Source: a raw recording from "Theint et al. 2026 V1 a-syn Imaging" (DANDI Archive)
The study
Thy1-jRGECO1a mice were injected in primary visual cortex (V1) with alpha-synuclein pre-formed fibrils, which seed aggregates, or a control solution, then imaged awake through a cranial window over the following months. The study asks how cortical alpha-synuclein pathology affects spontaneous and visually evoked activity.

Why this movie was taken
It is one of many recordings in the collection, not chosen for its content, and may be uneventful. Mouse 271, awake and head-fixed, faces a black screen 8 months after injection; no visual stimulus is given. The file does not say whether it received fibrils or control. The red indicator jRGECO1a brightens in neurons and their processes when they fire; it does not report aggregates. Upper layers of V1, depth not given. Left: fluorescence. Right: rise above each pixel's 30th percentile in this clip, black 0% to white +69%; faint flickering grain is photon noise. Pixels 1.1 µm. Excerpt of 600 of 3000 raw frames (10 per s), four averaged per frame: 150 frames, 0.4 s apart, 0 to 59.6 s. Smoothed and rigidly aligned; motion in depth remains, bleaching uncorrected. Averaging blurs brief events.

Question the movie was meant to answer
What spontaneous activity, if any, occurs in this field, where and when?

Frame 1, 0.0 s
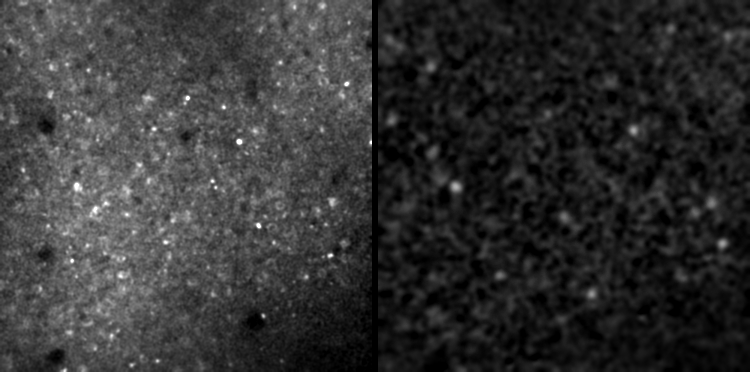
The tissue is upper-layer visual cortex, where pyramidal neurons recurrently excite one another and local interneurons restrain them. Spikes open voltage-gated calcium channels, and jRGECO1a brightens as calcium rises, then dims as it is cleared, with a half-decay of about 110–180 ms in Thy1 lines (PMC6181368). In those lines the indicator is mostly in projection neurons, so inhibitory firing is probably largely unseen. With the screen black, any activity should come mostly from ongoing cortical and thalamic input and the animal's behavioural state. Fibril-seeded synuclein could change that balance, but this mouse's treatment is unknown.

Fine-grained neuropil, a mesh of dendrites and axons, fills the field, and many faint rings about 10 µm across lie within it: these are probably pyramidal somata with labelled cytoplasm and a dark nucleus. The larger dark gaps are probably vessels cut across. Several of the brightest puncta, including the most intense one near the centre, show no rise above baseline, so they are not firing strongly now. They may be indicator held in lysosomes, as reported in these lines (PMC6181368), or autofluorescent granules.

The network looks quiet and sparsely active: roughly ten small, scattered sites are modestly elevated, without a field-wide rise. They could be somata or dendrites cut across, each with calcium above its own baseline. One frame cannot show whether these are beginning, decaying or brought into focus by motion.

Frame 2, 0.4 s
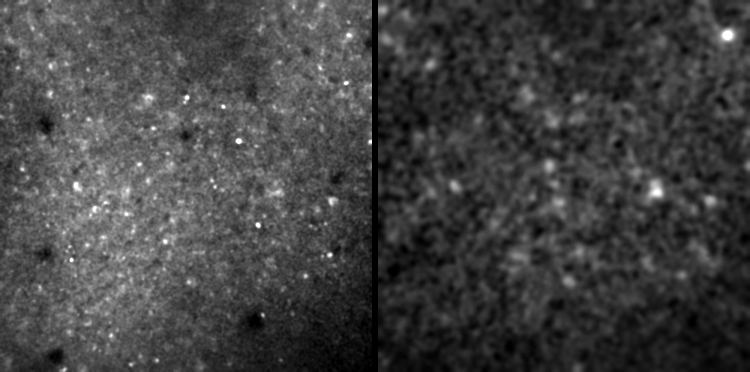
The network moves from scattered activity toward a weak shared rise: within 0.4 s the neuropil brightens by about 7%, most clearly through the middle of the field and less along the lower edge. Because neuropil signal pools calcium from many fine dendrites and axons, this probably reflects a modest wave of synchronous input, perhaps tied to a change in arousal. The constant puncta stay equally sharp and bright, so a shift in depth is not the likely cause.

Two compact sites stand out above this. One, near the upper right corner, was barely elevated before and is now near the top of the scale, with a matching bright spot in the raw fluorescence. The other, right of centre, is a patchier cluster that could be a small soma or neighbouring processes. Several sites elevated at 0.0 s have meanwhile faded, as expected if their calcium was being cleared.

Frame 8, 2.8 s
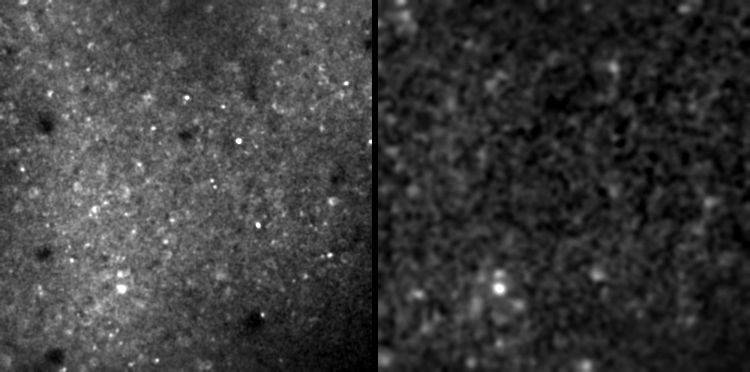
The network keeps a moderately raised shared level while individual neurons take turns above it. The neuropil rise of 0.4 s eases only partly by 0.8–1.2 s and is back at about the same height at 1.6 s, strongest toward the upper right; it then falls by about 4% but stays above its starting level to 2.8 s. Repeated lifts of this kind fit recurring waves of common input, and the constant puncta keep their brightness through them.

The bright upper-right site fades over about 0.8 s while a close neighbour rises and then decays, and two sites on the left flare at 1.6 s and are gone by 2.0 s, as expected for short bursts followed by calcium clearance. The cluster right of centre is different: it weakens, brightens again near 2.0 s and fades by 2.8 s, suggesting repeated firing of one cell or several adjoining processes.

The strongest site now, at lower left, was only slightly raised at 2.4 s. It and a smaller spot just above it brighten together, so they may belong to one neuron or to two coactive neighbours.

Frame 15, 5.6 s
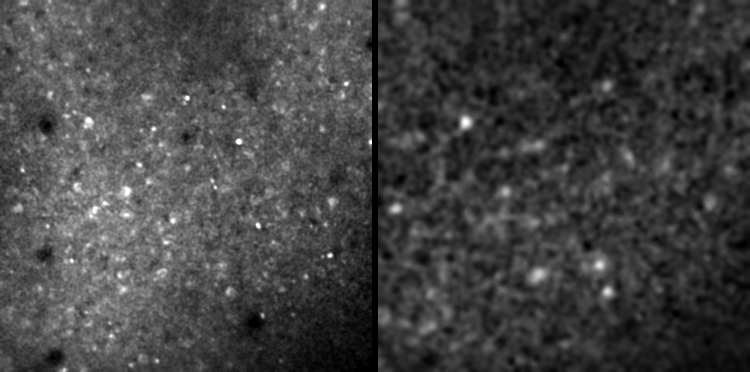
The network stays in its asynchronous mode, with small groups of sites taking turns over a fluctuating shared level. The strong lower-left site dims by 3.2 s, and at 3.6 s its small neighbour just above flares alone, then fades through 4.0 s to near baseline at 4.4 s. Because the two separate in time, I now favour two neighbouring cells or processes with partly shared input over a single neuron.

Near 4.8 s a pair at the lower left and another at the upper right are active together; both linger more dimly at 5.2 s, consistent with calcium clearance after short bursts. A site at the upper-left border of the field is stronger still at 4.4–4.8 s. By 5.6 s a different set has risen within one frame: an upper-left site, one near the left edge and three at lower centre. One of the three looks like a faint ring in raw fluorescence, suggesting a small soma with a dim nucleus.

The neuropil dips by about 5% at 3.6 s, climbs steadily to 4.8 s, dips again and is high at 5.6 s. Shared input therefore recurs about every second or two, once building over more than a second; steady puncta make depth motion an unlikely explanation.

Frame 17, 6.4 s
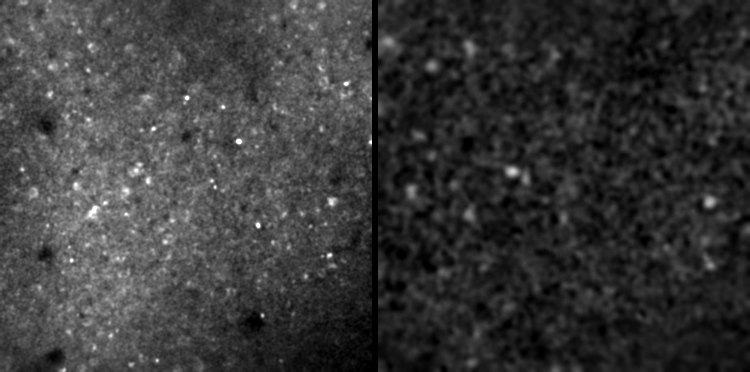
The network reaches its highest shared activity so far, then falls back. At 6.0 s about ten scattered sites are bright, several near the top of the scale, while the neuropil lift seen at 5.6 s grows further; by 6.4 s both have subsided, the neuropil by about 8% in one frame. This overlap suggests a short wave of shared input that pushed some cells or processes to fire, with local inhibition probably keeping most others silent.

The sites differ in timing. One at the right was faint at 5.6 s, peaks at 6.0 s and remains clear at 6.4 s, and a close pair left of centre also lingers; these probably kept firing a little longer. The central site and two at lower left disappear within one frame, as did the lower-centre sites of 5.6 s. With a half-decay of 110–180 ms reported for Thy1 jRGECO1a lines (PMC6181368), calcium clearance alone allows that, and the constant puncta show no shift in focus.

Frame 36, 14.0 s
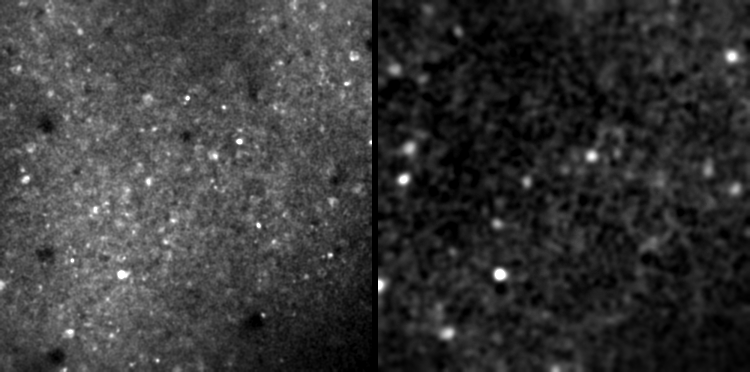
The network keeps its turn-taking pattern, but several neurons now fire for longer or repeatedly. An upper-left site is strong from 6.8 to 8.0 s, is back near baseline at 8.8 s and glows weakly again at 11.6 s. A ring-shaped soma at lower right rises abruptly to the top of the scale at 7.6 s and stays there to 8.4 s. A lower-left site is active at 8.8 s and again, more strongly, at 12.4–12.8 s. Signals this long or recurrent fit sustained or repeated bursts, probably whenever recurrent excitation briefly outweighs inhibition.

A shared rise at 12.0–12.8 s lifts neuropil broadly, by about 6% in its first frame, with several lower-left sites active together. One of them then brightens further and holds the top of the scale from 13.2 to 14.0 s, so it kept firing. At 13.2–13.6 s, with neuropil low again, it is joined by a left-edge group and an upper-right site; by 14.0 s a central site is bright and neuropil is rising. Strong local firing therefore does not require a peak in the shared wave, and a general focus shift explains it poorly.

Rings in raw fluorescence at active sites mark them as somata with dark nuclei.

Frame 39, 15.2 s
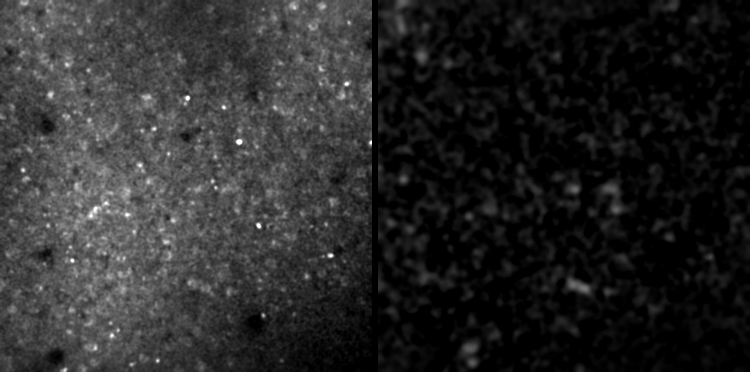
The network passes from a shared rise with scattered firing into a lull, its quietest moment so far. The lower-left soma active since about 12 s is still strong at 14.4 s and nearly gone by 14.8 s, as expected for rapid calcium clearance once firing stops. Most of its companions fade sooner, while a different set flares at 14.4 s, at upper left, centre and lower right, over a broad neuropil lift. One of these, beside the brightest central punctum, stays active at 14.8 s, when a lower-left site becomes the strongest.

By 15.2 s only faint remnants persist at lower left and right of centre, and neuropil has dropped by about 9% across the field. Shared excitatory drive probably waned, perhaps with a change in arousal. The constant puncta keep both their sharpness and their brightness through this fall, which argues against a focus shift, and their steadiness supports the idea that they are not firing.

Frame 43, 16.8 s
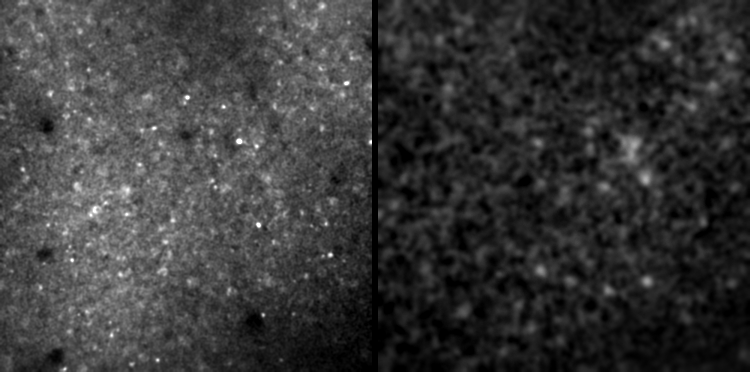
The network goes from its deepest lull yet to a shared rise. Neuropil sinks further to 16.0 s, lifts by about 8% across nearly the whole field by 16.4 s and rises further at 16.8 s, which would fit returning common drive, perhaps with a change in arousal. Even in the trough, a left-side pair and an upper-right site fire. The brighter member of the pair is gone by 16.4 s, as expected for calcium clearance, whereas the upper-right site weakens but stays above baseline, so it probably kept firing at a lower rate.

With the lift, a compact site right of centre peaks at 16.4 s and dims by 16.8 s, while two lower sites stay active. A diffuse patch and a compact neighbour then appear above and to the right of it, possibly locally coupled processes and a soma.

The constant puncta and the dark vessel-like gaps keep their contrast within its usual frame-to-frame scatter, so movement in depth probably contributes little. Neuropil and local sites are therefore best read as rising together in response to shared input.

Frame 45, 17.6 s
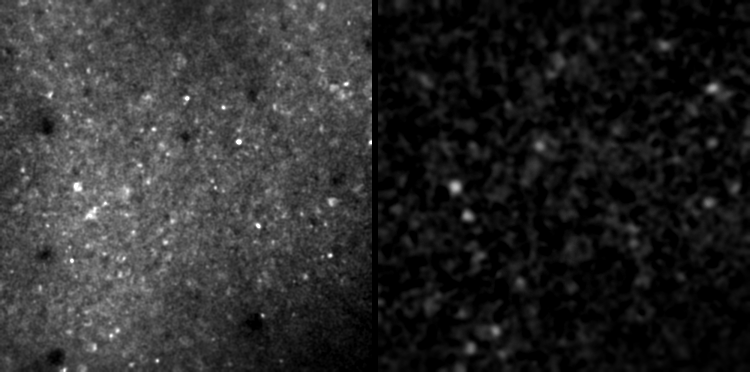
The network drops out of the shared rise and returns to sparse, asynchronous firing. Neuropil falls in steps through 17.2 and 17.6 s, by about 6% in all, as would fit waning common drive and calcium clearance. The diffuse patch and its compact neighbour fade by 17.2 s along with it, so they probably took part in the shared wave.

Local activity continues as the neuropil sinks. A left-side site appears at 17.2 s and stays strong at 17.6 s, when a close neighbour below it, active in the preceding lull, has brightened again; the pair is probably two cells with overlapping input. Near the right edge, one site peaks at 17.2 s and dims by 17.6 s. By 17.6 s an upper-right site and a lower-left pair have also come up. Firing at these sites therefore again does not depend on a visible shared wave.

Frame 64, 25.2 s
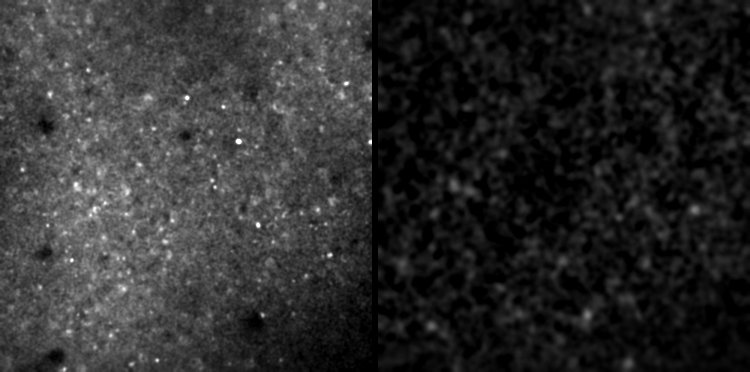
The network swings between shared activity and near silence, with one vigorous recovery, and ends quiet. At 18.8 s about ten scattered sites are active over a broad neuropil lift; at 20.0 s neuropil drops about 7% in one frame to its lowest yet and nearly every site is silent. The constant puncta hold steady, so waning common drive plus calcium clearance would explain this, perhaps with a change in arousal.

Firing restarts at once. At 20.4 s a right-side site reaches the top of the scale and a lower-centre site flares; at 20.8–21.2 s neuropil is up again, a left-side site is at the top of the scale and a lower-left site joins it. This wave has ended by 21.6 s. From 22.4 to 23.6 s the neuropil lifts again, but at 22.8 s with only weak local peaks. Shared input can thus apparently stay mostly subthreshold for cells here.

Some sites recur. The left-side site, strong at 17.6, 18.8 and 20.8–21.2 s, is only faint at 25.2 s. The lower-centre site, active at 18.8 and 20.4 s, flares again at 24.0 s, when little else is firing. By 25.2 s it has faded, with a dimmer spot just above, probably a neighbour.

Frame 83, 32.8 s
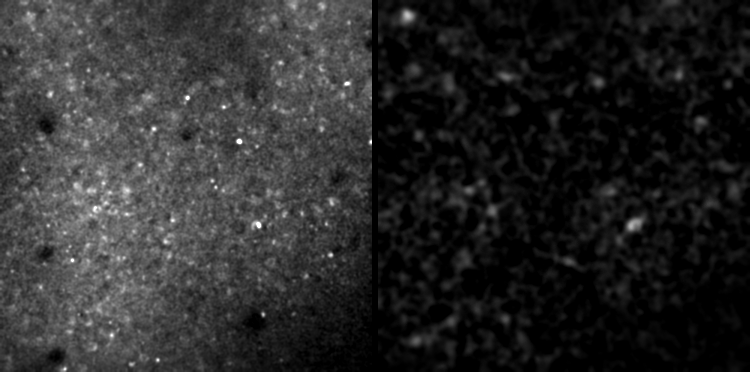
The network falls almost silent, then bursts into one of its sharpest shared rises before returning to turn-taking. Neuropil builds to 26.0 s, nearly vanishes by 26.8 s, and at 27.2 s jumps about 13% in a single frame, most in the upper half, as an upper-left trio and other scattered sites flare together. Constant puncta barely change, so this is probably a burst of common input rather than a focus shift. The trio is nearly gone by 27.6 s; weaker regional lifts follow at 28.0 s toward the upper right and 29.2 s at upper left.

The left-side site, faint at 25.2 s, is strong by 27.6 s. A weak, beaded row extends from it toward the centre, suggesting one neurite carrying calcium along its length, although a chance line of neighbours is possible. A different left-side site is active at 30.4 s. A lower-left site flares at 28.8 s, is silent at 30.4 s and returns at 31.2–31.6 s in the same place, which fits repeated bursts with calcium clearance between them.

By 32.8 s those are near baseline, while an upper-left site and one right of centre are active. The latter, which also flared at 29.2 s, is a ring-shaped soma with a constant punctum on its rim, as lysosomal indicator inside a neuron would look. A thin oblique streak at lower centre probably marks another active process.

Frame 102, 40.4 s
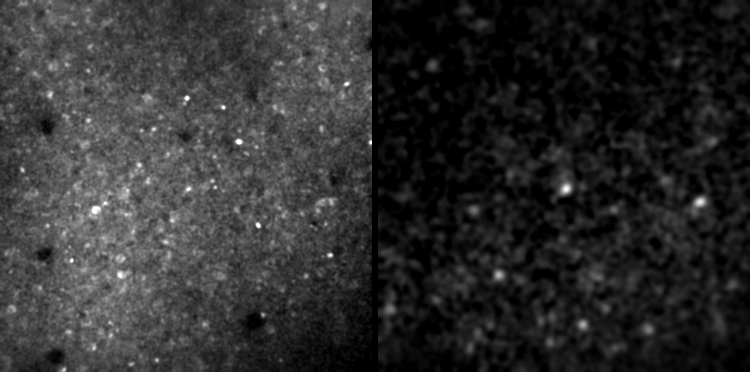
The network rises into shared activity, falls into a near-silent trough, then restarts unevenly. Neuropil lifts broadly at 34.0 and 35.2 s, becomes concentrated in the upper and left parts by 36.8 s, and is almost absent at 39.2 s. Common drive probably waned, perhaps with a change in arousal, while calcium was cleared.

The upper-left site from 32.8 s dims at 33.2 s, climbs again to a higher peak at 34.4 s and is gone by 35.6 s, so it fired at least two bursts. A different upper-left site then nears the top of the scale at 36.8 s, alongside weaker neighbours, and is gone by 38.0 s. One lower-left site is active at 38.0 s, nearly silent at 39.2 s and back at 40.4 s, consistent with separate bursts. A central site flares strongly at 38.8 s in the otherwise quiet field.

At 40.0–40.4 s neuropil partly returns, by about 8%, mainly in the middle and lower field, while a central and a right-side site peak. The constant puncta dim slightly at 40.0 s, so some movement accompanies this rise, but a loss of focus would not by itself brighten the neuropil.

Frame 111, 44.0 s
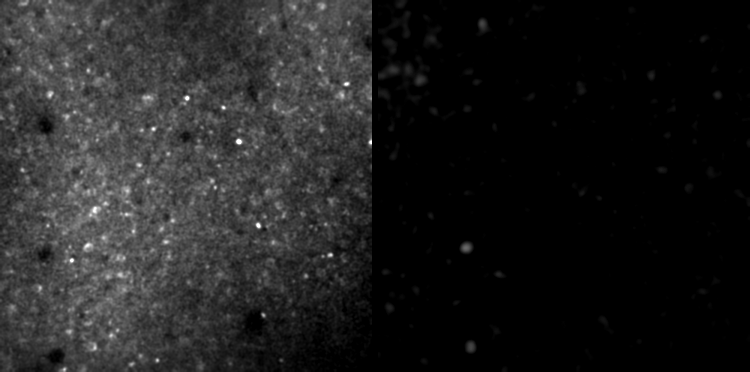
The network slides from its shared rise into another near-silent trough while one neuron keeps firing. Neuropil stays lifted through 40.8 s, shrinks to weak central and lower patches by 41.6 s, shows patchy activity toward the top at 42.4 s, and is nearly gone by 43.2 s. Common drive probably waned, perhaps with arousal. The constant puncta blur slightly around 41.2 s, so some movement occurs, but they are sharp again in the trough itself.

A lower-left site, active at 40.4 s, dims, brightens at 42.4 s, weakens, stays visible at 43.2 s and is faint by 44.0 s. These returns amid falling neuropil suggest repeated bursts with partial calcium clearance between them. Its neighbour just above reaches the top of the scale at 40.8 s and is gone by 41.6 s, and the one just below flares at 41.2 s, so these adjoining cells can fire separately.

Upper-left and right-side sites join briefly around 42.4 s. At 43.6 s neuropil lifts for one frame with a strong site near the lower edge; puncta blur again there, so I trust that lift less. By 44.0 s that site is fading, and a different lower-left site, ring-like and probably a soma, stands out in the quiet.

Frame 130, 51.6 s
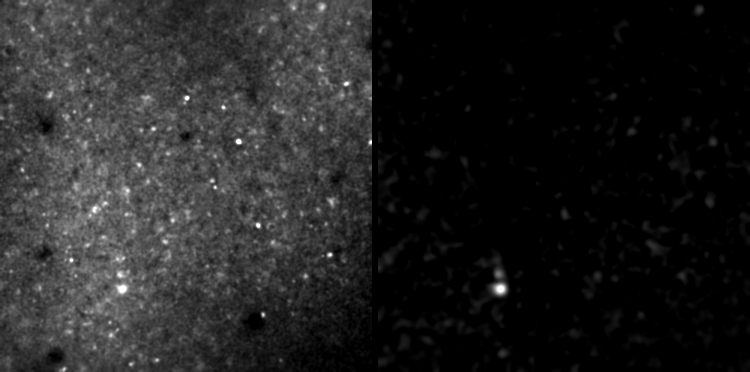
The network emerges from its trough, falls silent, rebounds in a brief broad burst, then recovers regionally and ends with strong local firing. At 45.2 s neuropil lifts, most at upper left, while an upper-left pair and a lower-centre site become strong. The upper member of the pair peaks at 45.2 s and the lower at 46.0 s; by 46.4 s the upper is gone and the lower persists, so they are probably separate cells with overlapping input.

Almost everything is quiet at 48.0 s. One frame later neuropil jumps by about 12% and about ten scattered sites flare; this shared burst lasts through 48.8 s and is gone by 49.2 s. The constant puncta do not brighten with it, so a sudden volley of common input is more likely than a focus shift.

The next lifts are regional: mainly lower left at 50.4 s, broad at 50.8 s, then the upper half at 51.2 s. Shifting local input could explain this, although puncta blur at 51.2 s. A lower-left pair is modestly active at 50.4 s. By 51.6 s its lower member reaches the top of the scale and is obvious in raw fluorescence, even as neuropil falls; with sharp puncta, this is probably a strong burst by one neuron.

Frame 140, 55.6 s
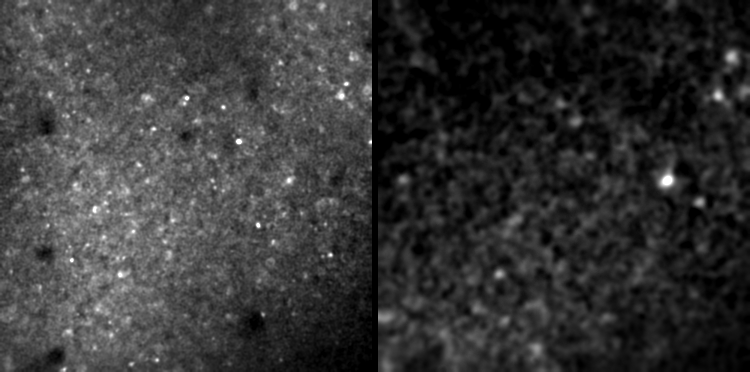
The network goes from near silence into separate local bursts, then a broad shared rise. The lower-left burst holds its peak through 52.0 s and has cleared by 52.8 s; puncta are streaked and lose about a quarter of their contrast at 52.4 s, so movement makes that frame's central patches unreliable. The upper member of the pair then takes over: faint at 52.8 s, modest at 53.6, strong at 54.4–54.8 and weaker by 55.6 s, while its partner stays quiet. Each is a disc about 10 µm across, with centres about 15 µm apart, so they are most simply two adjoining somata that can fire independently.

At 54.4 s a central site flares over a brief neuropil lift and is nearly gone by 54.8 s. It adjoins a constant punctum in a frame where puncta are slightly blurred, so motion may contribute. Left-edge and lower-edge sites brighten instead as neuropil falls.

Neuropil rises at 55.2 s and by 55.6 s is lifted widely, most toward the lower field, with strong firing right of centre and weaker upper-right sites. The constant puncta are sharp and unchanged in brightness, so common drive has probably returned.

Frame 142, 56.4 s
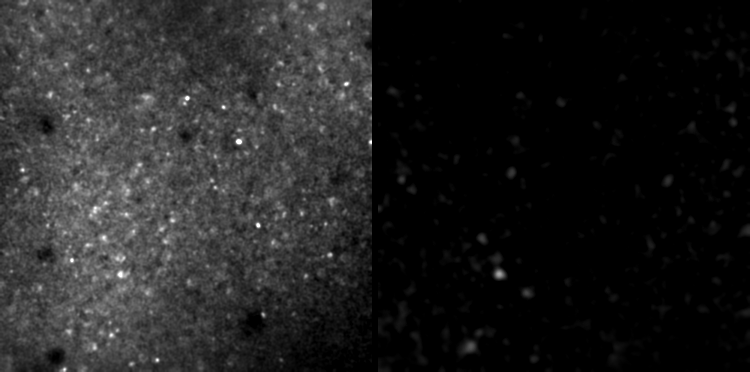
The shared rise spreads, then collapses, leaving a few local bursts still decaying. At 56.0 s neuropil remains lifted and extends further into the upper field. By 56.4 s it has fallen about 13% in one frame, across the whole field. With a half-decay of 110–180 ms in Thy1 jRGECO1a lines (PMC6181368), calcium clearance can be this fast once common drive stops, and the constant puncta do not dim with it, so a focus shift is not needed.

Individual sites change on their own schedules. The strong site right of centre is still bright at 56.0 s and almost lost by 56.4 s, whereas the upper-right sites are already clearly dimmer at 56.0 s. A lower-left site, modest at 55.6 s, peaks at 56.0 s and remains the clearest at 56.4 s, with weaker companions above and below it. Their joint persistence suggests overlapping input to neighbouring cells. Another site near the lower edge flares at 56.0 s, obvious in raw fluorescence, then mostly disappears within one frame, as a short burst followed by clearance would.

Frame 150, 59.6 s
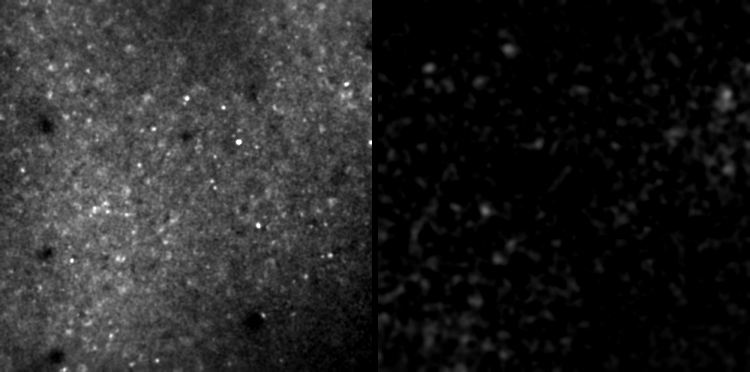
The network drifts between regional and shared activity, nearly falls silent, and ends in a weak, uneven recovery. Neuropil lifts slightly on the left at 56.8 s and mainly at lower left at 57.2–57.6 s, then subsides. At 58.4 s about ten scattered sites fire together over only a small neuropil lift, so a volley of local firing need not come with a strong shared wave. By 59.2 s almost only one upper-left site remains. Common drive probably waned while calcium cleared.

Several sites follow their own course. One left of centre builds from faint at 56.4 s to strong at 57.6 s, but is lost by 58.0 s. A lower-left site and one near the left edge are already modest at 58.0 s and strong at 58.4 s, so they were firing before the peak of the volley.

By 59.6 s different upper-left sites and a right-edge cluster are weakly active. The minute thus shows turn-taking by individual somata over intermittent shared rises, most of which came without any brightening of the constant puncta that would signal a change of focus; it cannot reveal this mouse's treatment.

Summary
Upper-layer V1 pyramidal neurons excite one another under local inhibition. Their spikes admit calcium, which jRGECO1a reports until it is cleared. Throughout this minute the network shows turn-taking activity: small groups of sites, many of them ring-shaped somata about 10 µm across, brighten and are replaced by others. Most rises last 0.8 s or less at half height, and nearly half of about 200 sites fire more than once, including a left-side soma at 1.6, 17.2–18.8, 20.8–21.2 and 27.6 s and a lower-left soma at 3.6, 12.0–14.4, 54.4–54.8 and 56.0 s.

Broader neuropil rises are superimposed, among them 0.4, 1.6, 4.8, 6.0 (the highest), 12.0–12.8, 14.4, 16.8, 18.8, 20.8–21.2, 27.2, 35.2, 40.4, 48.4–48.8 and 55.6–56.0 s. Near-silent troughs occur around 16.0, 20.0, 26.8, 39.2, 44.0, 48.0, 53.2, 56.4 and 59.2 s. The sharpest steps, up 13% at 27.2 s and 12% at 48.4 s and down 13% at 56.4 s, take one frame. Fluctuating common drive, perhaps linked to arousal, would explain this. Neuropil is about 11% dimmer and local events fewer in the last 10 s than in the first; uncorrected bleaching or slow drift may contribute, so I infer no lasting decline in firing.

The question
Spontaneous activity clearly occurs, as brief local calcium rises scattered across the field, most often at lower left, and as intermittent shared rises. Frames at 6.0, 13.6, 27.2, 48.4 and 51.6 s show it well. Local firing and neuropil tend to rise together: the number of active sites follows the neuropil from frame to frame (correlation about 0.75).

Motion in depth is unlikely to explain most of this. Constant puncta do not brighten or dim with the neuropil, and vessel-like gaps keep their contrast; puncta do blur when the tissue moves, most at 52.4 s and less at 41.2, 43.6, 51.2 and 54.4 s, so those frames deserve caution. Falls within 0.4 s fit the 110–180 ms half-decay reported for Thy1 jRGECO1a lines (PMC6181368). Spike counts, the source of the common drive and its link to behaviour remain unresolved, and nothing here reveals treatment or a synuclein effect.

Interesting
1. Two adjoining lower-left somata, centres about 15 µm apart, take turns. The lower fires without the upper at 21.2, 41.2 and 51.6–52.0 s, the upper without the lower at 3.6, 13.2–14.4 and 54.4–54.8 s; they brighten together at 2.8 s. Confidence is high that they are separate cells; shared input is likely only in part, and alternation by inhibition is a guess. Longer correlations, then paired recording or single-cell stimulation, would test it.

2. Shared input and local firing are coupled but separable: sites are strong over low neuropil at 13.6 s, whereas neuropil lifts with weak local peaks at 22.8 s. In other V1 recordings neuropil is coherent over at least 200 µm, far more than cells are with one another (PMC5519560). Common input may sometimes stay subthreshold for the imaged cells; confidence is moderate. Pupil and running records, with a calcium-insensitive reference, would separate drive, arousal and motion.

3. Several puncta, including the central one, stay bright with little change, and one sits on the rim of a soma that fires at 29.2 and 32.8 s. They are probably lysosomal jRGECO1a, which is known in V1 neurons (PMC4846379) and in Thy1 lines (PMC6181368); lipofuscin is possible. I am fairly sure they are not strongly active. Spectral imaging, unlabelled littermates and LAMP1 staining would distinguish these.

